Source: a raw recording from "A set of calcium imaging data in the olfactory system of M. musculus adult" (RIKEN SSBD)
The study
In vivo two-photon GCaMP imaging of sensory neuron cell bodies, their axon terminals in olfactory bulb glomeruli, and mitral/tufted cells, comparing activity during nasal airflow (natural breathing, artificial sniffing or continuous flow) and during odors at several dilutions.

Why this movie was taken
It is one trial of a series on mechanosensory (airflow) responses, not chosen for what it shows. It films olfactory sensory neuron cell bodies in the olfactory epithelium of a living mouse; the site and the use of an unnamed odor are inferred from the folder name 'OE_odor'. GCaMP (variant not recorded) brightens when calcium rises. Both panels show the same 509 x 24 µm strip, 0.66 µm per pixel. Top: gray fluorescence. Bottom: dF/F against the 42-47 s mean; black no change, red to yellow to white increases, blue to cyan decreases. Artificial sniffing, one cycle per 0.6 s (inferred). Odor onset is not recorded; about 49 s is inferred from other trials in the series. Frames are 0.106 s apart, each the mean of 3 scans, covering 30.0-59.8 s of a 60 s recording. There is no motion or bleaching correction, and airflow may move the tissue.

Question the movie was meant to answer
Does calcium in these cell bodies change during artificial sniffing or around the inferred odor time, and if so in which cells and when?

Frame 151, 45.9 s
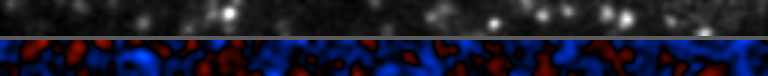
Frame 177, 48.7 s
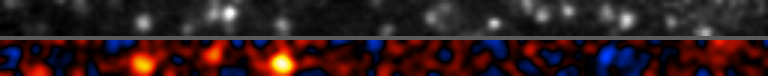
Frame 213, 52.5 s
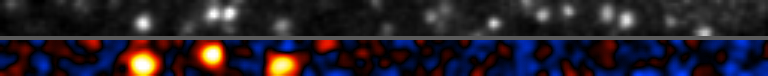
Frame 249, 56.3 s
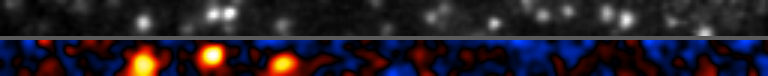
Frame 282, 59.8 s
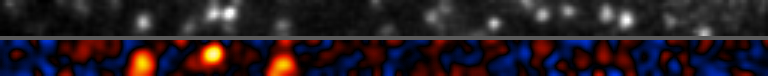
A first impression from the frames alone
Three neurons sharing one stimulus rise and recover on different clocks, and the order of rise does not predict the order of decline. Frames and notes: the once-faint soma leads and reaches nearly two-thirds of its peak within one sniff. The other two build over about five sniffs. One slow riser, the cell beside the bright neighbor, then keeps nearly three-quarters of its peak at the end, while the other slow riser and the fast riser keep about half. The notes report the same fast cell and the same least-declining cell in three other trials. Sharing a slow rise but not a decline argues against one common odor time course with simple scaling. Inference: receptor affinity and off-rate, calcium-calmodulin adaptation, calcium extrusion, or GCaMP saturation could differ by cell. The cells lie under 100 µm apart, so odor access is a less obvious cause, though still possible.

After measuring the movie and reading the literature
Three smell neurons brighten and fade at different speeds
Three neighbouring smell-sensing cells in a living mouse respond to the same (probable) odor with different but repeatable speeds: one rises early, two rise slowly together, and one of those slow two then fades much less than the others, which fits the variety between individual smell neurons that has already been published.

Cause could not be tested here: odor identity, concentration, onset and offset are unrecorded and no blank trial was available. What follows is kinetics in three cells of one field.

Of 21 cell positions measured, three light up strongly just after 48 s, on different schedules. The once-faint cell reaches about 80% of its plateau by 49 s while the other two are at 40%. Those two climb together for about five sniffs. From about 52 s their paths part: the cell beside the bright neighbor still holds 70% of plateau at 58-60 s, the other slow riser 49%, the fast riser 54% (means of four trials). The fast cell is first in 4 of 4 trials and the same slow cell declines least in 4 of 4.

The display could have produced this, since two cells clip to white near their peak. Measuring only pixels that never clip, or assuming other gamma values, leaves the pattern unchanged, as does separating the cell from its neighbor; drift and bleaching are too small. The sniff-by-sniff flicker is different: nonresponders flicker as strongly, some in opposite phase, so it is probably tissue motion and says nothing about single-sniff timing.

The first reader argued against one common odor time course with simple scaling. That narrow claim holds. But one shared time course is not excluded: with its own saturation and its own loss rate per cell, a common drive fits within trial scatter and predicts held-out trials as well as the cell's own average does. Against my reading, dropping saturation costs little on held-out trials, the model is flexible, and it shows sufficiency, not mechanism. The statement that rise order does not predict decline order rests essentially on one pair; the fast riser and slow riser L are not cleanly separated in decline, and 'two-thirds within one sniff' is only approximate.

The decline may be adaptation or recovery after odor. Indicator level, affinity, calcium extrusion and very local odor access remain unseparated; intrinsic differences are likeliest (inference, about 0.75).

The source paper, probably Iwata and colleagues 2017, could not be read; the file name suggests such traces may be plotted there. PMC7335155, the nearest paper opened, states that response kinetics across sensory neurons in one field are highly diverse and each cell's waveform is remarkably stable across trials when respiration is stabilized. PMC9354957 reports waveform and latency varying from cell to cell. This movie is a clean, small example of that published diversity; what remains is one pair of cells with equal rise and unequal decline.

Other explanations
1. Local odor access or clearance (sorption, mucus, airflow) differing over about 45-90 µm. For: delivery and airflow were not measured, and repeatability does not exclude it. Against: L and M, about 47 µm apart, rise together. About 0.12.

2. GCaMP level or indicator saturation as sole cause. For: R has the largest dF/F (1.8-2.0). Against: static nonlinearity alone fails (chi2/dof 19), open loops; L and M have similar brightness and dF/F yet part in decline. Sole cause 0.05; contributor about 0.5. Calcium buffering by the indicator would act as a per-cell leak and remains possible.

3. Display clipping, gamma, neighbor spill, drift or bleaching. Against: survives on unclipped pixels, three gamma assumptions and unmixing; neighbor and nonresponders flat; four trials agree. Small axial movement was not measured directly. About 0.03.

4. Decline is recovery after odor offset rather than adaptation during odor. Decline begins near 51.5-52.5 s in all three cells; offset is not recorded, so this is open. It changes the meaning of the difference, not its existence.

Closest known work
PMC7335155 (nearest; text passages opened; its Supplementary Fig. 1 not seen): in mouse sensory neuron cell bodies imaged in vivo, calcium response kinetics across cells in one field are 'highly diverse' and each cell's waveform is 'remarkably stable across trials of the same odor when respiration is stabilized'. Same: preparation type, diversity, repeatability. Left as new: only that, among three cells, two with equal rise differ in decline; the passages read do not separate rise from decline.

PMC9354957 (passages opened): 410 neurons responding to methyl tiglate; waveform and latency varied from cell to cell; adaptation in receptor-ligand dynamics or calcium handling raised for long odors. Differs: no rise/decline comparison in the passages read.

PMC8059884 (passages opened): glomerular glutamate signals vary in latency and slow adaptation or facilitation over sniffs, depending on concentration; much attributed to sensory neurons. Differs: measured in the bulb.

PMC3325939 (abstract only): lobster receptor neurons with intrinsically different temporal patterns.

PMC6597857, PMC8085013 (search openings only, not opened): inhalation-linked sensory input dynamics; response dynamics of a defined mouse receptor.

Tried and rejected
Static common signal plus per-cell saturation: rejected. One leak for all cells plus own saturation: fails on held-out trials for M and R, though that fit may not have fully converged. Own leak without saturation: incomplete, misses R's early rise relative to L, but only slightly worse on held-out trials. Clipping, gamma, neighbor spill, lateral motion, bleaching: tested, do not explain it. Sniff-locked ripple as a calcium readout: rejected, because nonresponders ripple as strongly and with both phases. Ranking R against L in decline: not cleanly resolved. Adding the weak cell at x 80 or the one-trial cell at x 671: too noisy or not repeated. The dF/F panel was not used for kinetics because its color scale tops out at +90%. The source paper was searched for and not found.

